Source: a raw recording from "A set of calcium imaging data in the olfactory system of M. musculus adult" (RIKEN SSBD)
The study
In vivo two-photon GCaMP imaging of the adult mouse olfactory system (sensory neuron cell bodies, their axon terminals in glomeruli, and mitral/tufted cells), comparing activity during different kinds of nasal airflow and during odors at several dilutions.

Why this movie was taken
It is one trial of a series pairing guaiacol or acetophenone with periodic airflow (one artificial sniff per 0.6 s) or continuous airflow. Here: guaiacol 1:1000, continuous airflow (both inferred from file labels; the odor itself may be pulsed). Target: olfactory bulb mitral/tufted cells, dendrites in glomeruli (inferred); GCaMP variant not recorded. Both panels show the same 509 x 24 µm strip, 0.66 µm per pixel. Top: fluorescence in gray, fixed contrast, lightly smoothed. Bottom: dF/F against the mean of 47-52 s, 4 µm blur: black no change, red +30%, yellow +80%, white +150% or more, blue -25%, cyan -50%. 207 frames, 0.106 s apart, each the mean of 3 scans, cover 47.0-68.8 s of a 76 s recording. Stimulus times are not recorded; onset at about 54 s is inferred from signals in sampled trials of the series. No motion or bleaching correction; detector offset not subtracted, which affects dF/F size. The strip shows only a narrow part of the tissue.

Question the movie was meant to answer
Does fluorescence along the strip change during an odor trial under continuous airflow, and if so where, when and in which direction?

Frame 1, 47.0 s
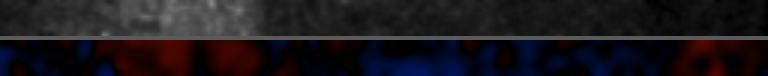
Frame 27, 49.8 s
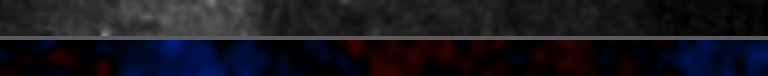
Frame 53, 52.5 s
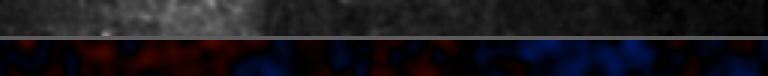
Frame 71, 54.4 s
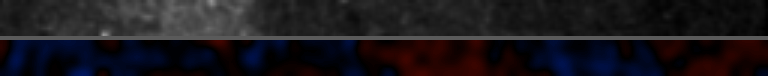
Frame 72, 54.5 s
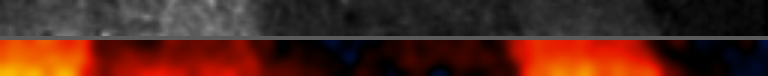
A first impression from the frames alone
The bright tuft's high resting fluorescence seems to be mostly ongoing calcium activity, which guaiacol switches off for seconds. Seen: before the odor this tuft is clearly the brightest tissue. From about 65 s its raw signal has sunk so far that it barely stands out from its surroundings, and dF/F is about -37% and locally lower. Dense GCaMP expression alone should leave the tuft bright. The detector offset was not subtracted, so the true fractional loss is probably larger. Inference: its output neurons were tonically active in continuous air. The notes report that the same tuft follows periodic air before the odor, so the tonic drive could be airflow acting on its sensory neurons. The odor would then leave those neurons, or their synapses, adapted or inhibited. A resting signal that reports tonic airflow drive would make every dF/F baseline in this series depend on flow.

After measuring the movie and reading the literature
Glomerulus loses half its resting glow after guaiacol
In three of three guaiacol trials in one imaged strip of mouse olfactory bulb, the patch that looks brightest at rest lost about half or more of its calcium-indicator light for several seconds after the odor, so much of its "resting" brightness was probably ongoing nerve activity, although what drove that activity was not tested.

Not tested: nothing here stops the airflow, images a calcium-blind marker or sensory axons, or follows the tissue beyond 68.8 s. What drives the resting activity, and why it stops, is therefore inference.

What is seen: before guaiacol one glomerular tuft is the brightest tissue in the strip. Afterwards it falls from 237 to 109 and from 240 to 109 in the two continuous-air trials, and to about 111 in the periodic trial: three of three. Neither of two acetophenone trials leaves a lasting loss. The dimming is not confined to the tuft; it covers the left 94 columns of 256, including a region with a different response during the odor. Right of it, tissue stays near baseline or above. The dF/F panel understates the loss because of the detector offset; 37% becomes about 51-54%.

Three results suggest that the missing light was calcium. Flicker shared by both halves of the tuft falls to 2-3% in both continuous trials, where uniform dimming would leave 21%. In the periodic trial the sniff response falls from about 340 to about 22 as the light reaches its floor, then begins to return. Acetophenone lowers the same tuft without exciting it first, clearest in trial 138.

Several results weaken this. After guaiacol the tuft's fine texture changes reproducibly (r about 0.65 with before, against 0.97 for acetophenone), which different active dendrites or a small axial shift could cause. Flicker falls partly in a right-hand region that hardly dims. GCaMP's nonlinearity exaggerates loss of flicker. The floors in the two airflow modes agree only to about 20%.

Processing: averaging three scans and light smoothing cannot make a seconds-long, twofold, guaiacol-specific loss. The excerpt does hide recovery, the narrow strip hides the rest of each glomerulus, and a single plane cannot exclude axial movement.

"Switches off" needs qualifying: guaiacol first excites the tuft more than twofold, and silence follows. Airflow drive is plausible because the tuft follows artificial sniffs, but the spatial match between loss and sniff response reflects brightness. Adaptation of sensory input and inhibition in the bulb both remain open; published glutamate imaging favors reduced input.

The nearest paper opened shows that glomeruli carry unequal resting calcium that depends on spikes, sensory neurons, nasal airflow and cholinergic input. What remains new is only the joint loss of resting light, flicker and sniff response after an odor, in one field. The likely source paper could not be opened and may plot it.

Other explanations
1. Dense expression alone plus focus change: lateral shift is 0 and the loss is guaiacol-specific (3 of 3 against 0 of 2), with neighbors nearly flat; but the texture change means axial shift is not excluded. Under 7% for the full loss.
2. Acid quenching after strong firing: predicts flicker at 21%, not 2-3%; x 90-110 and x 175-212 were excited about 4-fold and end near baseline; acetophenone dims without excitation. But those neighbors were dim at rest and may differ. Under 7% as main cause.
3. Blood absorption or vessel dilation: 54% beside -4% neighbors, and the flicker loss, argue against. No vessel was measured. Under 3% for the full loss.
4. Bleaching: level is the same in 141 and 142 (240, 237) and steady in acetophenone trials. About 1%.
5. Display or offset: understates rather than creates the loss.
6. Tonic drive other than airflow (spontaneous sensory firing, external tufted cells, cholinergic drive, ambient odor): fits all data, about 60%.
7. Lateral inhibition from x 125-165, still about +200% when the tuft is low: in acetophenone 138 it is about +235% while the tuft is at baseline, which argues against it as sole cause. About 10-15%.

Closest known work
NEAREST OPENED: PMC13116878 (Fink et al. 2026): ratiometric imaging in awake mice shows glomerulus-specific resting calcium, its unevenness wiped out by TTX and lowered by nostril plugging, sensory-neuron ablation and cholinergic block. Same: resting brightness differs between glomeruli through ongoing activity, partly airflow- and sensory-driven. Differs: drugs and plugging, not seconds after an odor. LEFT AS NEW: only the joint post-odor loss of resting light, shared flicker and sniff response in one tuft.
PMC3578271 (opened): tonic juxtaglomerular cells lose calcium when odor stops their firing (median -88%), with fast recovery and some rebound. Same kind as the acetophenone response; different cell type.
PMC8059884 (opened): suppressive mitral/tufted calcium signals nearly always come with a glutamate drop, favoring reduced input.
PMC4585128 (opened): 30 s odor lowers later glomerular odor responses for minutes, attributed to the periphery; resting level not the topic.
Iwata 2017: not opened. PMC3778317: abstract only, basal forebrain raises spontaneous mitral/tufted firing.

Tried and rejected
- Loss against sniff modulation across pixels (r = 0.96) as proof of airflow drive: rejected, brightness drives both; fractional r = -0.25; within the tuft r = 0.50.
- Loss is nearly proportional to resting brightness inside the tuft (51-63%), so the loss map cannot separate activity from expression.
- Noise intercept in periodic movies: invalid, sniff modulation dominates variance.
- First registration script failed; its replacement tests lateral, not axial, shift.
- Left-region flicker is inconsistent (to 0.7% in 142, 29% in 141) and x 175-212 flicker also falls (31%, 59%), so flicker supports but does not prove silence.
- Texture change dismissed as noise: rejected, it is reproducible.
- "Same floor" in both airflow modes: kept only to about 20%.
- My earlier word "reversible": within these excerpts only the periodic trial shows partial return.

